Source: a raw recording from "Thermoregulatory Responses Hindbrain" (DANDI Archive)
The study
The authors image hindbrain neurons in larval zebrafish while a heating laser drives a slow, randomly fluctuating temperature and the tail is tracked, to ask how hindbrain activity relates to temperature and thermoregulatory behaviour.

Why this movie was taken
It is one recording of many, collected plane by plane in several fish; nobody chose it for what it shows, and it may be uneventful. Fish19, 5 days post fertilisation, is pigment-deficient (mitfa -/-; elavl3-H2B:GCaMP6s +/-; vglut2a-mCherry +/-). The single grey panel shows nuclear GCaMP6s: round spots are neuronal nuclei, brighter as calcium rises with activity. mCherry is not shown. It is one two-photon horizontal plane (16 of 30) of the dorsal hindbrain, 0 to 493.3 s in 197 frames, each averaging 6 raw frames (about 2.5 s), so faster changes are blurred. Pixels are 1 µm. Warming runs throughout: 22.1 °C at 0 s, 25.6 °C by 20 s, then about 24.8 to 27.0 °C in the 10 s samples. Tail movements (outside the image) were detected at 11-15, 129, 226-227, 280-282, 383, 418 and 446-449 s; small ones may be missed. Contrast is fixed; no motion or bleaching correction was added. The view may be rotated or mirrored.

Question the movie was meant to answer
Does the activity of hindbrain neurons in this plane change with temperature or tail movements, and if so where and when?

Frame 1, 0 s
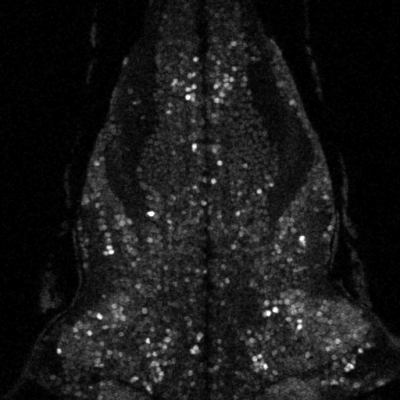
The hindbrain of this larval zebrafish contains the circuits that turn sensory input into swimming and turning. Its neurons lie on either side of a dark midline, and the narrow end probably leads toward the spinal cord while the broad, densely packed end is probably the cerebellar region. The dark lateral bands with few nuclei are probably neuropil, where axons and dendrites meet; a nuclear reporter leaves such zones dim even when their synapses are busy.

When a neuron fires, calcium enters the cell and spreads into the nucleus, where GCaMP6s brightens and then fades over seconds, so this signal reports sustained or repeated firing better than single spikes. In other larval zebrafish work, heat detected by sensory neurons reaches hindbrain cells that encode temperature level or its change, and these influence swimming. Here warming will test whether cells follow temperature, movement, both or neither.

At 22.1 °C, before most of the initial rise, most neurons show low signal. A minority are bright, including paired paramedian groups toward the narrow end and scattered cells in both broad lateral lobes. These may be tonically active, or may simply express more indicator; one frame cannot separate the two, and none can yet be called heat-responsive.

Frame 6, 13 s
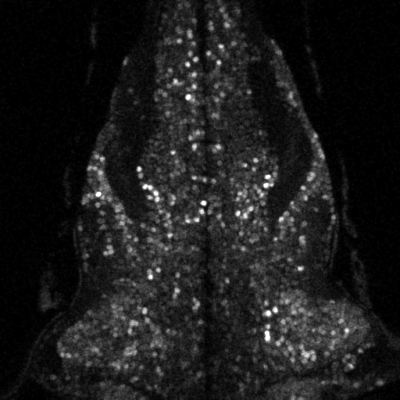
Neurons across much of the hindbrain became active together between 10 and 13 s, within the swim detected at 11–15 s. Nuclear GCaMP6s rose in one frame step on both sides: in rows of cells along the inner borders of the neuropil, in the lateral strips, in cells beside the midline, and in paramedian columns reaching the narrow end. The bilateral spread suits recruitment of premotor circuits plus feedback from the movement. But temperature was also climbing, so heat drive is not excluded. Nuclei smear slightly along the head-tail axis, so the swim is shifting the tissue and some cells may have moved into the plane.

Both broad lobes, possibly cerebellar granule cells, had already gained bright cells by 8 s, before any detected movement. This could reflect warming, swim preparation or spontaneous activity.

Several cells bright at 0 s, notably near the broad end, faded by 5–8 s. Those were therefore probably active, not simply rich in indicator, perhaps responding to scan onset.

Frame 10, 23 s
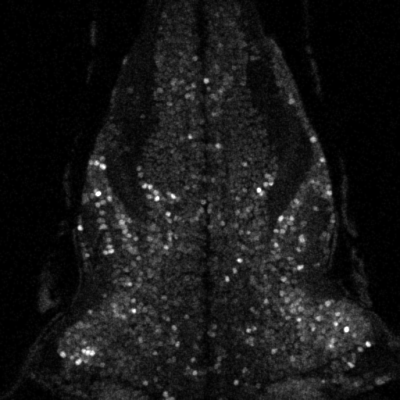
The broad burst of activity subsided as swimming ended, leaving a smaller set of active neurons. Recruitment stayed high through 15 s, when the rows beside the neuropil were brightest, then fell. The paramedian columns toward the narrow end were largely dim by 20 s, below their level before the swim, while rows beside the neuropil and cells in the lateral strips outlasted them. Temperature had reached 25.6 °C by 20 s, so the fading cells do not simply track its level; they fit movement or the rate of warming. The persistent cells could follow warmth, hold a post-swim signal or be showing slow nuclear calcium and indicator decay.

From 18 s, a cluster at the outer edge of one broad lobe and an oblique trio beside the midline stood out and were still bright at 23 s, making them candidates for delayed or heat-related activity.

The broad end blurs at 15 s, when the swim smears nuclei most, and sharpens with different cells visible, so a depth shift adds to the change there.

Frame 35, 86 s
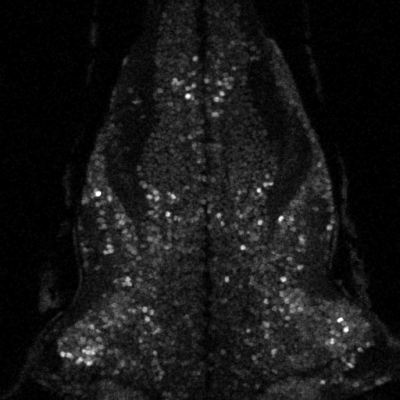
Without any detected swim, hindbrain neurons kept switching on and off in separate local groups, and one of these groups followed warming. The cluster at the outer edge of one lobe faded by 33–43 s, flared at 50–53 s as the bath rose from 25.2 to 26.1 °C, and returned, larger, by 83–86 s as it climbed again from 25.0 °C at 70 s. Its cells therefore fit the rate of warming better than its level, though a few coincidences cannot prove it. The oblique trio broke up into individually active cells.

The paired paramedian groups toward the narrow end, nearly silent at 20–30 s, recovered gradually on both sides from 33 s, then dimmed again at 81–86 s. Because they were also bright at 22.1 °C, warmth alone is unlikely to set their level; release from post-swim suppression is possible.

The rows along the inner neuropil borders had largely faded by 33 s, consistent with swim-related calcium decaying. They strengthened again by 76–86 s, mainly on one side. A slight smear of the tissue at 81 s suggests a small undetected movement, although warming was under way too. Cells in the lateral strips stayed bright, through tonic activity or high expression.

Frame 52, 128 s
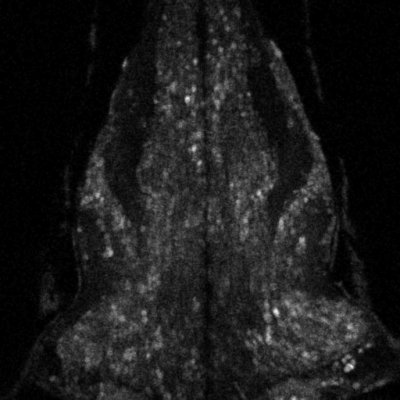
The fish is moving its tail, and the movement appears to carry the brain with it. At 128 s nuclei in the middle and broad end smear along the head-tail axis, in a frame averaged over about the time of the swim detected at 129 s, probably because muscle contraction shifts tissue. Hazy brightening there cannot be read as recruitment. Rounder nuclei newly visible toward the narrow end could be activated premotor cells, as at 13 s, or cells from another depth.

Before this, local activity kept changing without a detected swim. The paired paramedian groups remained active, the inner neuropil rows weakened, and the outer-lobe cluster faded after 86–91 s, once the bath stopped warming at 26.9 °C, which suits a response to the rate of warming. A short row beside the midline, on one side, built up gradually, stood out from about 101 s and persisted to 126 s. This might be preparation for swimming, a temperature response or spontaneous firing; one swim cannot decide.

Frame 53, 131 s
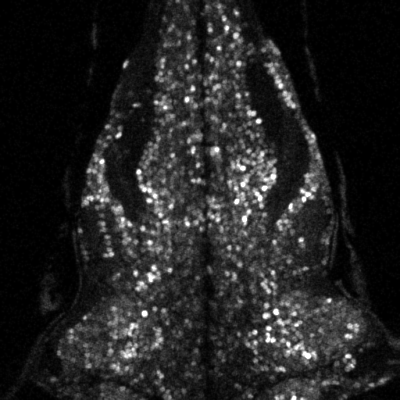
The swim detected at 129 s is followed by a second hindbrain-wide rise in activity, with much the same anatomy as the first. Nuclear GCaMP6s is now high in the rows lining the inner neuropil borders, in the lateral strips, in many cells toward the narrow end and in the medial parts of both broad lobes. Both sides take part, but the group beside one neuropil is denser and brighter, perhaps reflecting a turn or a slightly tilted plane.

Because the bath had already warmed and was steady near 26 °C, the initial heating ramp is not needed for this pattern. Shared motor commands plus sensory feedback fit better, although a brief temperature change could have triggered the swim.

Nuclei are sharp again, which exaggerates the gain over the smeared frame. The faint background nuclei no longer match those seen before the swim, so the tissue has probably settled at a slightly different depth and some bright cells may be new to the plane. Landmarks such as the ring of cells in one outer lobe still match, so displacement is unlikely to explain it all. The short midline row did not brighten further, so it probably is not part of the swim-related group.

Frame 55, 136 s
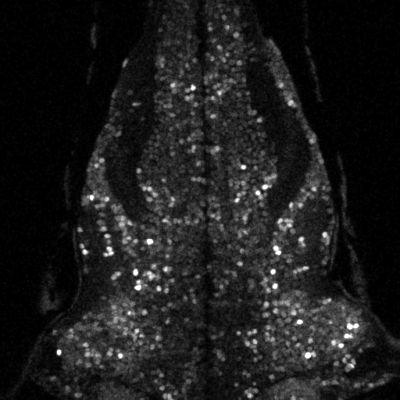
The hindbrain-wide burst is ending, and activity is passing to a smaller, different set of neurons. Between 131 and 136 s nuclear GCaMP6s falls stepwise in the lateral strips, the medial parts of both broad lobes and most cells beside the neuropil, a speed that fits indicator decay after firing stops near the end of the swim. As after the first swim, some cells on the inner neuropil borders outlast their neighbours, on both sides. They may keep firing, or simply have started with more calcium.

Other neurons brighten while the burst fades, which slow decay cannot explain. They include single cells and pairs between the neuropil and the lobes on both sides, and cells at the outer edges of the lobes. The outer-edge rise recalls the cluster seen from 18 s, so a delayed post-swim signal, perhaps sensory feedback or rebound from inhibition, now seems plausible. Temperature drive remains possible, and cells absent at 131 s could have settled into the plane after the movement.

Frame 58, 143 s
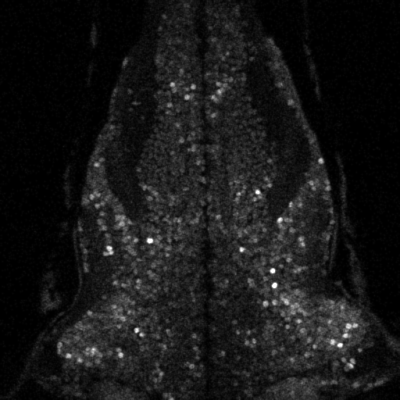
The swim-related activity has now largely drained from the hindbrain, and a few neurons are left active against a quiet background. With no new swim detected, nuclear GCaMP6s falls steadily from 136 to 143 s in the rows along the inner neuropil borders, the lateral strips and many cells toward the narrow end. That gradual loss fits calcium clearance and indicator decay after shared drive stops.

Cells flanking the neuropil-lobe gap now part ways: the bright pair on one side persists, while roughly matching cells on the other side fade by 141 s. The delayed signal I suggested is therefore not uniformly bilateral; the persistent pair probably keeps firing, although display clipping could hide some decay. One cell nearer the midline brightens from 138 s onward, so local recruitment continues.

The outer-lobe cluster remains active on one side. The midline row and most of the paramedian cells that were active before the swim are now near baseline, with only a few still visible, as after the first swim. That fits post-swim suppression, but fine nuclear detail has not returned to its pre-swim pattern, so the tissue may still sit at another depth and hide some of them.

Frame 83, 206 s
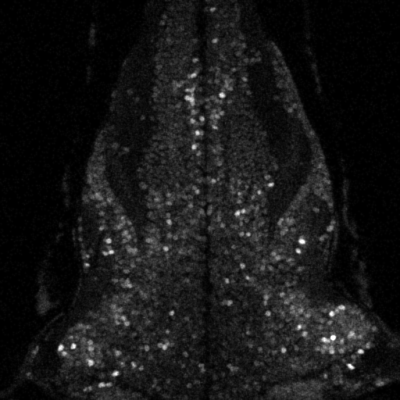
With no detected swim for over a minute, the hindbrain returns to local activity, and its clearest slow change is in the paramedian groups toward the narrow end. These groups brighten by 164 s and recruit a column of midline-hugging cells toward the broad end: first on one side, from about 160 to 200 s, then more strongly on the other by 196–206 s. The column was still quiet at 154 s, after the tissue detail had returned to normal, so the preceding loss was probably true silence after the swim. This slow rebuilding differs from the abrupt swim bursts and suggests a tonic drive that recovers over tens of seconds, although eye movements or falling temperature could contribute.

The outer cells of the two broad lobes flare at different times. One lobe is quiet at 186–196 s, as the bath cools from 26.4 to 25.0 °C, and active at 176 and 206 s, near or just before warming; the other peaks at 196 s, during cooling. They cannot share one response to temperature level, but opposite preferences for warming and cooling would fit. Their activity without swims weakens my delayed post-swim explanation. Two cells in one lateral strip brighten gradually through 196 s.

The pair near the neuropil-lobe gap dims by 154 s and loses prominence by 164 s, so its post-swim activity was transient.

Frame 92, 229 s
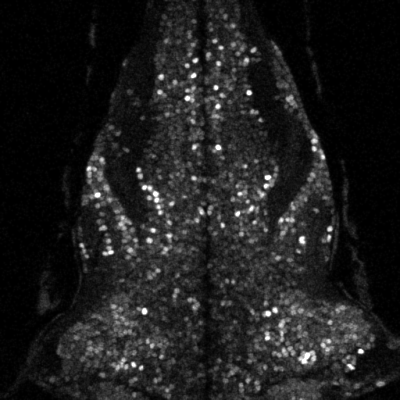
The third detected swim, at 226-227 s, is followed by a third hindbrain-wide burst, which strengthens the link between this pattern and movement. Nuclear GCaMP6s rises modestly by 227 s, then sharply by 229 s, in the inner neuropil rows, lateral strips and many cells toward the narrow end on both sides. One neuropil row forms a more continuous chain, and only one broad lobe gains a dense medial cluster, so recruitment is not symmetric. Shared motor drive and sensory feedback remain the likeliest explanation, though temperature may have triggered the swim.

Part of this network had activated earlier: around 211-216 s, paramedian, strip and neuropil-border cells brightened, and several had dimmed by 221 s. The bath warmed from 25.0 to 26.1 °C between 200 and 210 s, the steepest rise since about 90 s, and the outer cells of one lobe flared with it, so a response to warming is likely for some cells. The tissue also blurred slightly at 211 s, so a small undetected movement could have recruited the rest. Roughly mirrored cells at the medial lobe edges took part, then brightened strongly by 227 s.

Much of the outer-lobe activity faded by 221 s, before the swim. The midline-hugging column thinned by 211 s, so its slow drive stopped as this warming and possible small movement began.

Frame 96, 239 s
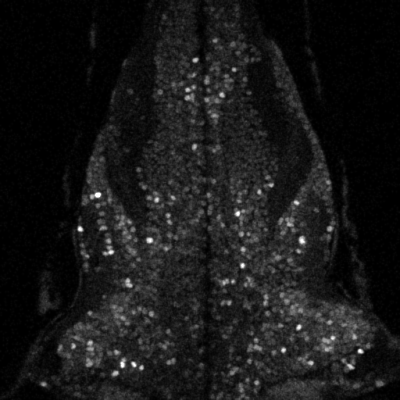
Activity in the swim-linked network drains over about 10 s, for the third time, while smaller sets of neurons become or stay active. Nuclear GCaMP6s falls progressively in the inner neuropil rows, much of the lateral strips and many cells toward the narrow end, fitting calcium clearance and indicator decay after shared drive stops. The roughly mirrored cells at the medial lobe edges decay unequally: one side is nearly gone by 234 s, the other only by 237-239 s. The dense cluster in one lobe also lasts to 234 s, perhaps through longer firing, although clipping could hide its early decay.

Late recruitment differs from simple decay. A cell beside the midline brightens from 237 s, and outer cells in the opposite lobe gain signal by 237-239 s. Outer-lobe cells also rose after the second swim, so I should not dismiss delayed feedback, though similar flares occur without swims and temperature remains possible. Some paramedian cells stay visible, but most of those active before the swim fall well below their earlier level, a third case that fits post-swim suppression of their slow drive.

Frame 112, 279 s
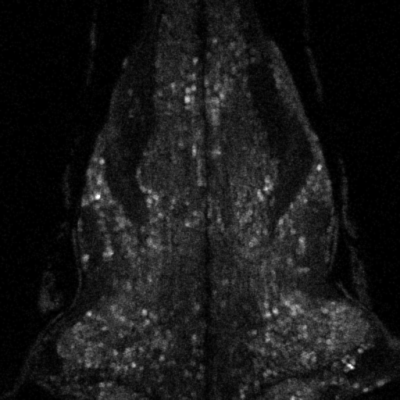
The fish is starting its fourth detected swim, at 280-282 s, and the movement again drags the hindbrain tissue: at 279 s nuclei in the middle and broad end smear along the head-tail axis, as they did at 128 s. Several rounder cells in both lateral strips look newly bright, perhaps the first recruited members of the swim-linked network, but a shift in depth could also reveal them.

Until then that network stayed mostly quiet, while local groups changed independently. Outer cells in one lobe peaked near 244-247 s and faded by 259 s, as the opposite lobe lost many of its bright cells. The bath rose from 25.9 to 26.8 °C between 240 and 250 s and then levelled off, so this lobe again fits a response to the rate of warming, with delayed feedback less needed. A single cell near the neuropil tip dimmed by 247 s and brightened again by 267 s without a detected swim, so it was reactivated, or moved back into focus, independently of swimming. The paramedian groups and the midline cells beside them rebuilt and were stronger by 259-272 s, which fits a slow tonic drive recovering after the last swim.

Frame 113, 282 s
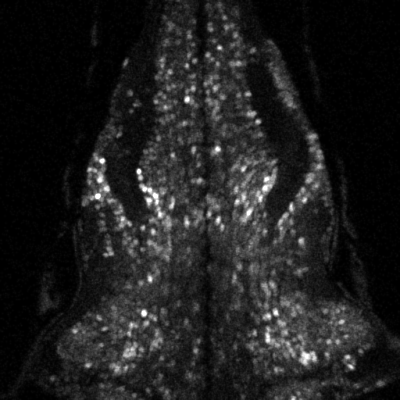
The fourth detected swim, at 280-282 s, recruits the hindbrain-wide network again, with much the same anatomy as before, which makes movement a more consistent partner of this activity than temperature. Nuclear GCaMP6s rises within one frame step in both inner neuropil rows, the lateral strips and many cells toward the narrow end. Cells flanking the midline between the rows join in. The roughly mirrored cells at the medial lobe edges brighten on both sides, so they now look like regular members of this network, probably driven by motor commands, sensory feedback or both.

In one lateral strip, the rounder cells bright at 279 s stay bright in place, which supports early recruitment there over a depth change. The paramedian groups show no comparable gain, consistent with separate tonic drive.

Outer cells in one lobe dim as its medial cells brighten. This could be suppression, but some nuclei are still stretched along the head-tail axis, so residual movement may contribute.

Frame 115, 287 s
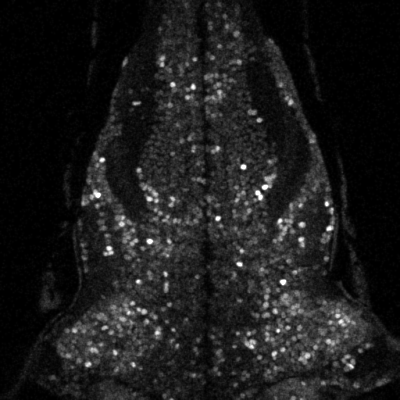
The fourth swim-linked burst is ending, and the neurons fall silent at different rates. Nuclear GCaMP6s drops first in many cells toward the narrow end and beside the midline, by 284 s, then in the lateral strips and one inner neuropil row by 287 s. Several cells in the opposite row stay bright, through longer firing or a higher starting calcium level.

Neurons around the neuropil-lobe gap, including a pair on one side, and cells along that side's outer margin brighten from 284 to 287 s. Similar late activity followed the second swim, so delayed feedback or rebound gains some support. Outer-lobe cells also recover, but smear had blurred them at 282 s, so suppression then is uncertain.

The mirrored medial lobe cells dim from 284 to 287 s at about the rate they showed after earlier swims, so calcium clearance explains them, while another roughly mirrored pair brightens nearer the neuropil. Fine nuclear detail, at the narrow end too, still differs from before the swim. The tissue therefore probably still sits at a slightly different depth, and some of the newly bright cells could lie outside the earlier plane.

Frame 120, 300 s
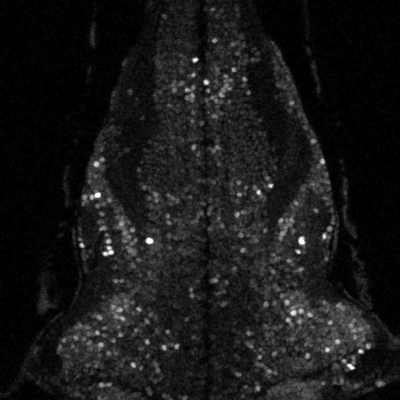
The burst tied to the fourth swim drains away over about 10 s, as after earlier swims, and only then does the brain tissue return to its earlier depth. Nuclear GCaMP6s falls through 294 s in the inner neuropil rows, including the brighter one, and in many medial cells of both lobes, which fits calcium clearance. The isolated cells that lit late in the middle and broad end, including the roughly mirrored pair, fade progressively from 287 to 294 s, as active cells would, so delayed feedback remains possible.

Between 294 and 297 s the tissue settles abruptly: the midline cleft sharpens and the faint nuclei change across the whole plane, with new ones flanking the cleft by 300 s. Cells appearing at this step should not be read as newly active. The single cell near the neuropil tip dims to 294 s and returns at 297 s, at the same step, so movement back into focus may explain its comeback.

Cells in the lateral strips stay bright throughout. A few paramedian cells remain visible, but most that were active before the swim are much dimmer, and the midline column is nearly silent at 297-302 s even with the tissue resettled, which supports true post-swim suppression.

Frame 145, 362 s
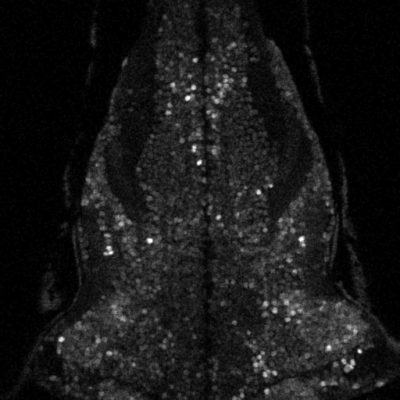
With no swim detected since 282 s, the swim-linked network stays mostly quiet while smaller groups change on their own schedules. The paramedian groups toward the narrow end again extend their activity along the midline toward the broad end: cells on one side brighten by 342 s and remain active at 362 s. Such a build-up has now recurred in swim-free stretches after being lost around swims, so a slow drive that swimming resets is plausible; slow cooling of the bath from 26.8 °C at 330 s to 25.4 °C at 360 s could also favour it.

Three cells in one broad lobe flare at 320 s and largely fade by 332 s, whereas a cluster near that lobe's medial, broad-end margin strengthens by 342 s and persists through the cooling. The opposite lobe, whose outer cells flared with warming before, does so again at 312-317 s and loses activity by 342 s. One shared thermal signal is therefore unlikely, but cells with opposite preferences for warming and cooling fit.

The single cell near the neuropil tip is dark or dim in samples from 310 to 352 s and bright again by 357-362 s, while nearby cells stay visible. Silence and refiring are therefore plausible for it, although altered landmarks at 332 s suggest some focus drift.

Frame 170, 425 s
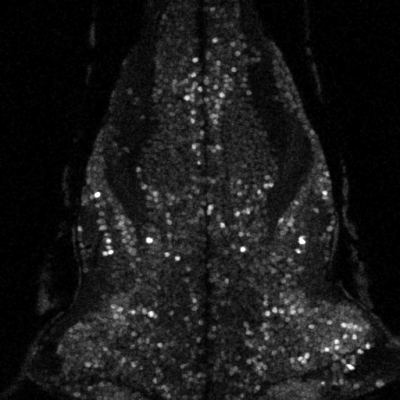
Two more swims, at 383 and 418 s, again coincide with activity in the swim-linked network, though more weakly. At 383 s neurons at the inner neuropil borders brighten on both sides, while movement slightly blurs the broad end; they peak at 385 s and weaken by 393-405 s. At 418-420 s both rows light up again, with roughly mirrored cells at the medial lobe edges, and are fading by 425 s. This time the tissue stays sharp and in place, so recruitment of the network cannot be an effect of displacement alone.

The midline extension of the paramedian groups thins by 393 s, then returns by 405-425 s. Swim-related suppression of that slow drive is possible, but the loss of paramedian activity is smaller here than after the stronger swims.

A bright cell between one neuropil tip and the midline appears by 388-393 s and a rough counterpart across the midline by 395-405 s; both persist at 425 s, so they probably fire tonically or have drifted into focus. The outer cells of one lobe strengthen by 393 s and again by 425 s, while those of the other fade, so any delayed feedback is lopsided. Opposite responses to temperature change remain possible; a shared response to its level does not fit.

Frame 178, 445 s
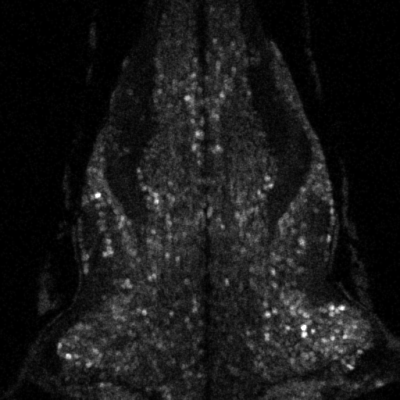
The sixth swim's activity drains away, and the next swim, detected at 446-449 s, is probably just starting. From 428 to 438 s nuclear GCaMP6s falls in the inner neuropil rows and medial lobe cells on both sides, again fitting calcium clearance. At 445 s the tissue smears along the head-tail axis, as at 128 and 279 s. Cells in both neuropil rows look brighter, slightly from 443 s on one side, perhaps early premotor recruitment. New bright cells in one lobe's medial part and outer edge could be recruited or shifted into the plane.

The two cells between the neuropil tips and midline now part ways: one fades between 430 and 438 s, while its counterpart stays bright to 440 s and dims only by 445 s. Neither fires indefinitely, and since they end separately, individual firing fits better than one shared silencing or a depth shift.

Some groups do not follow the network's decay. The midline column strengthens as the bath cools to 24.9 °C, clearest on one side, through 443 s, and one outer lobe stays active while cells at the other's edge brighten by 438 s, so their drive is probably separate. Cooling may favour the column, but time since the last strong swim could do the same.

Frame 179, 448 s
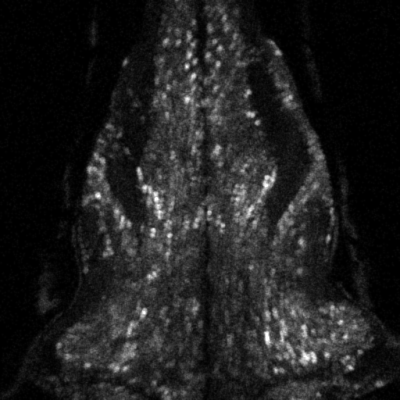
The seventh detected swim, at 446-449 s, recruits the hindbrain-wide network again, so the same anatomical pattern has now recurred with swims throughout the recording. Within one frame step, nuclear GCaMP6s rises in both inner neuropil rows, the lateral strips, many cells toward the narrow end and cells flanking the midline between the rows. Shared motor commands plus sensory feedback remain the best explanation; temperature, which was rising steeply from 24.9 to 26.2 °C, could still have prompted the swim.

Recruitment is uneven: three cells farther along one neuropil border brighten without an equally bright counterpart opposite, perhaps reflecting turn direction or plane tilt. Several bright cells in the midline column dim on one side, which fits swim-related suppression of that slow drive, although displacement could hide them.

Nuclei in the broad end are stretched along the head-tail axis, more than at 445 s, so the medial lobe brightening and loss of bright outer-lobe cells are ambiguous.

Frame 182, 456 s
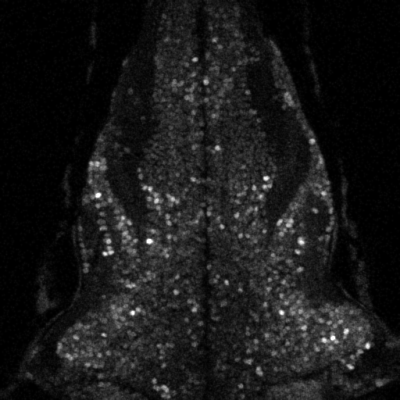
The network recruited by the seventh swim goes from peak to decay as movement ends. At 451 s nuclei are round again and the inner neuropil rows, lateral strips, midline-flanking cells and one lobe's medial cluster are brightest; nuclear GCaMP6s then falls through 453 and 456 s, as expected of calcium clearance after shared drive stops. The cells farther along one neuropil border fade with them, so they probably belong to this network despite being one-sided.

The paramedian groups and midline column toward the narrow end also dim by 456 s. The cells that were active there before each of the earlier strong swims lost most of their signal afterwards too, so this looks like a regular post-swim suppression.

In the broad end, different roughly mirrored pairs stand out at 451, 453 and 456 s. The tissue returns toward its earlier depth over the same frames, so settling explains this at least as well as sequential firing. Outer cells of one lobe brighten as its medial cluster fades, so delayed feedback remains possible but confounded. The cell near one neuropil tip stays bright, perhaps still firing.

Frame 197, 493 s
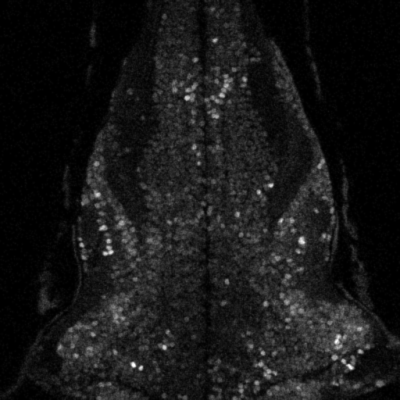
With no further swim detected, the hindbrain returns from the seventh swim's shared burst to separate local activity. Nuclear GCaMP6s in the inner neuropil rows fades mostly by 463-473 s, leaving a few active cells on one border. The bright cell near the opposite neuropil tip is lost by 463 s, so if it was still firing, that did not last.

The paramedian groups recover partly as the burst drains, brightening from 463-468 s and visible on both sides at 493 s, while the midline column stays quiet. This resembles the slow rebuilding after the earlier strong swims and fits gradual release from suppression.

Outer cells of one lobe flare at 468-473 s in changing subsets, then largely fade by 488 s; edge cells of the other are brighter at 481 s. Such late, unsynchronised timing fits local firing or opposite responses to temperature change better than simple swim feedback.

Over the recording, recurrent bilateral activity with swims is the clearest relationship. A weaker one is with the rate of temperature change between swims: outer cells of one lobe and cells in one neuropil row brighten on warming, while paramedian cells tend to dim. Slight tissue shifts accompany warming, so this needs confirmation.

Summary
The larval hindbrain turns sensory input and internal state into motor commands, and nuclear GCaMP6s reports its sustained firing over seconds. Two patterns alternated in this plane. With swims, many neurons became active together on both sides: the inner neuropil rows, the lateral strips and many cells toward the narrow, probably spinal, end. This was strongest at 13-15, 131, 229, 282-284 and 448-451 s and weaker at 385 and 420 s. Activity usually drained over about 10 s, fitting calcium clearance once shared motor drive, movement feedback or both stopped.

Between swims, smaller groups changed independently. Paired paramedian groups, with a column along the midline, built up slowly (95-126, 160-206, 255-275, 340-375, 432-443 s) and fell after each strong swim. Outer cells of the broad lobes, perhaps cerebellar granule cells, flared in changing subsets. Strong swims also displaced the tissue, for about 15 s after the second and fourth, so some brightening and dimming there reflects cells moving through focus.

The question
Activity clearly changes around all seven detected tail movements. The 418 s swim is the cleanest case: tissue stayed sharp and in place, yet both neuropil rows brightened by 420 s. The movie cannot separate command from feedback. Weaker activation at 76-86 and 211-216 s without detected swims came with slight blur of the tissue, so small undetected movements are possible.

For temperature, the level shows no clear relation, but its rate of change does. Away from swims, 69 of 930 nuclei correlated above 0.5 (positively or negatively) with the temperature change over the preceding 10 s; time-shifted temperature gave typically 1 and at most 13. Outer cells of one lobe (r 0.57) and one neuropil row (r 0.61) rose with warming; paramedian cells (r -0.42) and the other outer lobe (r -0.35) tended to fall. Warming also shifted the tissue by a few tenths of a micrometre, and after allowing for this about 23 nuclei remained, against 7 by chance. Small missed movements could also contribute, so confidence is moderate. It needs finer temperature values. Of two other fish examined, one showed an excess of temperature-related cells and one did not.

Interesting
1. Swimming may reset a slow paramedian state. Cells active beforehand lost about three quarters or more of their signal after the five strong swims (13, 129, 226, 280, 446 s), but only about a third after the weak ones (383, 418 s). The midline column stayed low after the tissue had resettled (154 and 297-302 s), then rebuilt over tens of seconds. Left and right groups varied together, which argues against a simple left-versus-right eye-position signal. Confidence is moderate. Motor-nerve recording with eye tracking in paralysed fish would test it.

2. One lobe's outer cells may report warming and the other's cooling. The first flared around 20, 50, 85, 214, 244 and 315 s, as temperature rose; the second peaked near 196 s, as it fell. Confidence is low to moderate, and the cerebellar identity is probable only. Granule-cell-specific GCaMP with stepped heating and volumetric imaging would separate this from depth shifts.

3. Warming and motor drive may meet in the swim network. One neuropil row followed the warming rate between swims, and part of the network activated at 211-216 s, during a 1.1 °C rise, 10-15 s before the 226-227 s swim. A missed small movement is the main alternative. Confidence is low; fictive recordings during heat pulses would decide.

